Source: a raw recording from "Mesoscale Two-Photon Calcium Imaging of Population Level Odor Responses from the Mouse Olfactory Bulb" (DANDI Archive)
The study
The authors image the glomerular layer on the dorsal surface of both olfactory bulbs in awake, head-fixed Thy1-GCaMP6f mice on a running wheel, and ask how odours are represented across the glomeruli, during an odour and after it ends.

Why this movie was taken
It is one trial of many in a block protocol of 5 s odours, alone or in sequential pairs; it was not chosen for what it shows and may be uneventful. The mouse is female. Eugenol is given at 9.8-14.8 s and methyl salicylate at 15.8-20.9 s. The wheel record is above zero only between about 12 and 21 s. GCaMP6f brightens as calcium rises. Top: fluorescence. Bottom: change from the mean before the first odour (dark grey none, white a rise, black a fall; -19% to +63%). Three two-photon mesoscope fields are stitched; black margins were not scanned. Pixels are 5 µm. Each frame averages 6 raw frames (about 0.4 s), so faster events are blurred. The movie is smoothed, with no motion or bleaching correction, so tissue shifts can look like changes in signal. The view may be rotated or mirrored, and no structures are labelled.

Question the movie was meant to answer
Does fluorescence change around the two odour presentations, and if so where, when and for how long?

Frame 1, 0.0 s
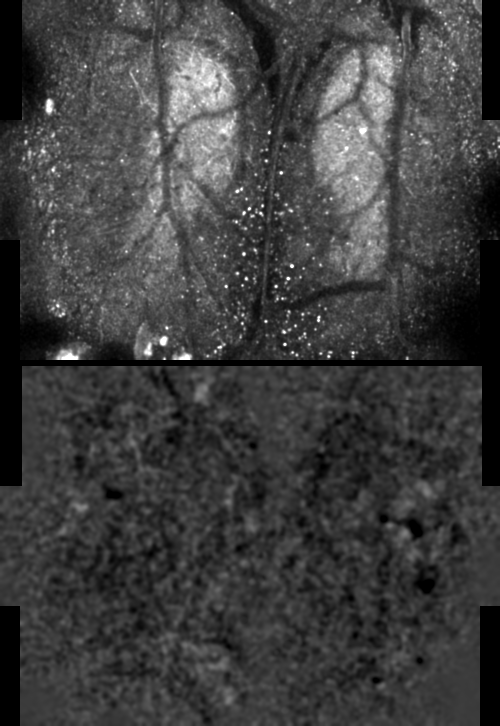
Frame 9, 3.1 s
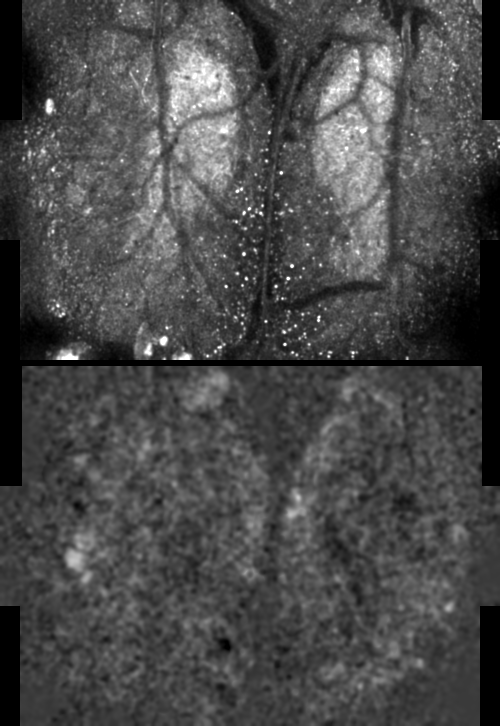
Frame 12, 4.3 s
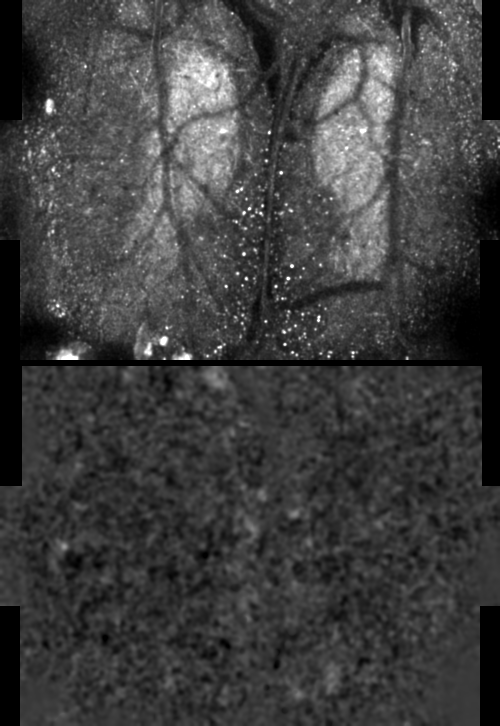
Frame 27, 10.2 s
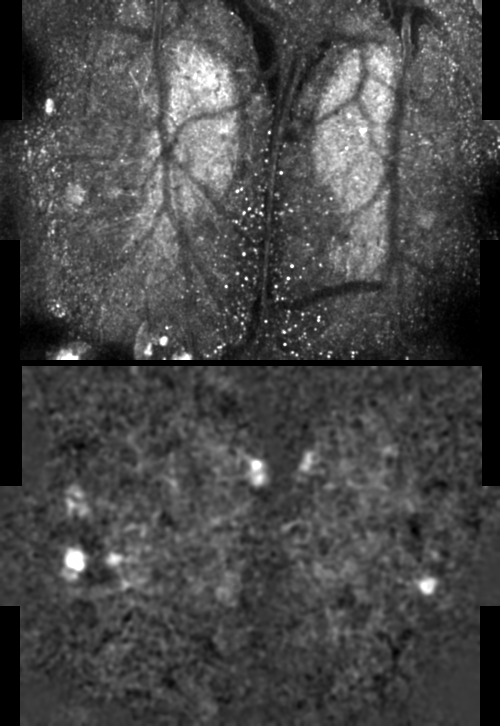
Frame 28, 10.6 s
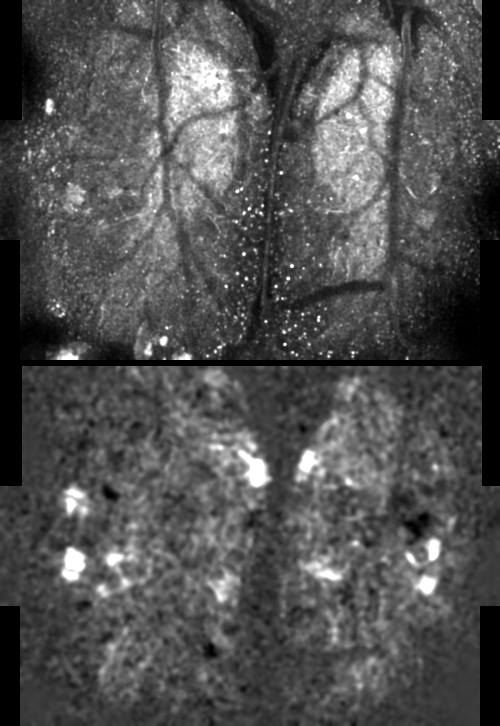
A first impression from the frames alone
A spontaneously active small tuft is below its mean in the eugenol frames and returns afterwards. Seen: a compact patch is raised at 1.6 and 6.7 s. The same place is dark at 10.6, 11.8 and 13.4 s while eugenol drives the neighbouring lateral tufts. It is raised again at 22.0, 23.6 and 40.8 s. The notes do not follow it; the stemmed dark tuft they describe is in the opposite bulb. Established: odours can suppress mitral and tufted cells through glomerular and granule-layer interneurons, and such suppression shows in calcium only if the cell was active beforehand. Inference: this is a candidate for lateral inhibition from the adjacent eugenol glomeruli. Caution: it is also dark at 0.0 and 52.6 s without odour, so its lows are not exclusive to eugenol, and its bursts within the baseline lift the mean it is compared with.

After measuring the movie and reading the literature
Bursting bulb spot stays quiet during eugenol
In the one trial available, a small patch of the mouse olfactory bulb that flares up now and then stayed quiet throughout a five-second clove-like smell, but it had already gone quiet almost three seconds before the smell began, so this trial cannot show that the smell silenced it.

The tests that would settle this, the site's other eugenol trials and blank trials, cannot be run: no other movie of this mouse was available. What follows is one site in one trial.

A compact patch on the lateral part of one bulb, about 120 by 80 µm, flares at irregular intervals. The first reader's description is right: its brightest point in the frames named as raised and its darkest point during eugenol are the same pixel. It does not follow the vessel or image shift.

During eugenol it shows a flare in 0 of 12 frames, against 26 of 124 elsewhere. Its mean, 16.9% below baseline after local correction, is lower than any other separate stretch of that length (next -10.8%), and this holds in a stricter comparison with eight independent windows. It flares again at about 18 s, during methyl salicylate, and strongly at 21.6 s.

That does not show that eugenol silenced it. The last flare before odour was at 6.7 s, and the patch was already low from 7.9 s. Eugenol frames are no lower than those pre-odour frames (p=0.45 corrected; in raw fluorescence they are slightly higher, p=0.77), although only four pre-odour frames exist. Any extra fall depends on how the reference ring is drawn, because the surround brightens. The quiet outlasts the odour, and its depth matches ordinary gaps: about 5 of the 17 points exceed such a gap, 2 in raw signal. Seven of 39 flaring sites, this one included, have a quiet gap as long, though in only two does the longest gap cover the whole odour.

A first screen suggested an excess of low sites during eugenol (8 of 57 against at most 4). A stricter one did not: 3 of 39 against at most 4. It kept an excess in 1 of 5 other movies, possibly a field-wide drift. An odour contribution therefore remains possible but rests on this site alone.

The mechanism is untested. The patch is uncorrelated with the adjacent tufts outside odour (r=0.03). Published suppressive mitral/tufted calcium responses usually accompany reduced glutamate input (PMC8059884), and strong lateral inhibition is scarce (PMC6367436). Sniffing was not recorded. Averaging to 0.4 s could hide brief weak flares but could not create a five-second lull; a one-minute excerpt could make a chance lull look special.

The source paper describes glomeruli suppressed during odour with rebound afterwards, and PMC11908152 is the nearest independent report. If real, this is an example of a known kind; nothing new is established.

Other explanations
1) Lateral inhibition from the adjacent eugenol tufts (about 10%, part of the odour share). For: 37 px (185 µm) from the upper tuft. Against: correlation with the two tufts outside odour is 0.03 and 0.03 (-0.19 and -0.21 over the whole clip, which includes the odour), no locked onset, no cell type or inputs known.
2) Reduced sensory drive or a sniffing change (about 25%, the rest of the odour share). PMC8059884 found suppressive mitral/tufted calcium responses nearly always with reduced glutamate input. Sniffing and glutamate were not recorded: untested.
3) Vessel dilation or focus (under 5%). The large vessel is still raised at 10.6 s and falls later; its correlation with the site is 0.00 (-0.12 outside odour); the ring rises 5.3%. Focus was not measured separately.
4) Motion (under 5%): shifts at most 0.15 px; wheel still at odour onset (movie metadata).
5) Baseline lifted by bursts: partly true. Only about 5 of 17 points in D, and 2 in raw, exceed an ordinary gap; subtracting a brightening ring adds the rest of the apparent depth.
6) Processing: 6-frame averaging (0.4 s) and smoothing blur brief bursts but apply equally at all times, so they cannot make a 5 s lull. They could hide short, weak bursts during odour. A 60 s excerpt with 9.8 s of baseline is too short to judge how often such lulls occur; this could produce the impression of an odour effect.

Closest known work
Nearest opened: PMC11908152 (passages): awake mouse mitral/tufted glomeruli suppressed by odour, more so as excitation grows. Same kind of event; differs in many concentrations and repeated trials. What is left as new here: nothing established; only that this site's quiet began before the odour in one trial.
PMC13066794 (opened, passages): same dataset, suppression of some glomeruli during odour; population analysis, no test against a site's own gaps.
PMC8059884 (opened, passages): suppressive mitral/tufted calcium responses nearly always with suppressed glutamate input; argues against assuming lateral inhibition.
PMC6367436 (opened, passages): light-driven lateral inhibition is scarce, from about 5% of surrounding spots, unorganized; electrophysiology and optogenetics.
PMC13116878 (opened, passages): stable basal glomerular activity that allows graded decreases; not bursts in one trial.
PMC4219419 (opened, passages): mitral, tufted and interneuron imaging; the passages discuss inhibition only generally.
PMC6474342, Economo et al. 2016 (not openable): known only by title and citations.

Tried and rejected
Population support: my first screen subtracted neuropil and kept vessel edges and dark surrounds of tufts. The stricter screen (raw signal, vessel sites removed, independent windows) gave low sites during the first odour v the highest clean window: main 3 of 39 v 4; rec_16120032 12 of 40 v 14; rec_16120034 18 of 25 v 7; rec_16120028 2 of 44 v 12; rec_16120026 0 of 60 v 55; rec_16120022 0 of 35 v 21. It has no neuropil correction, so field-wide drifts enter it, and the rec_16120034 excess may be one. I no longer use the first screen as evidence.
Possible mirror site (y166, x417): low during eugenol (-17.3% raw) and not low before, but clean windows reach -20.6 and its correlation with this site is 0.14; not called a homologue.
The strongest bursting site (y158, x250) also was low before odour and did not covary with this one (r -0.10).
Mouse 148 movies: alignment correlation 0.10, registration failed, map comparison uninformative (a check stopped with a script error at that step).
Vessel, motion and saturation: too small or wrongly timed.

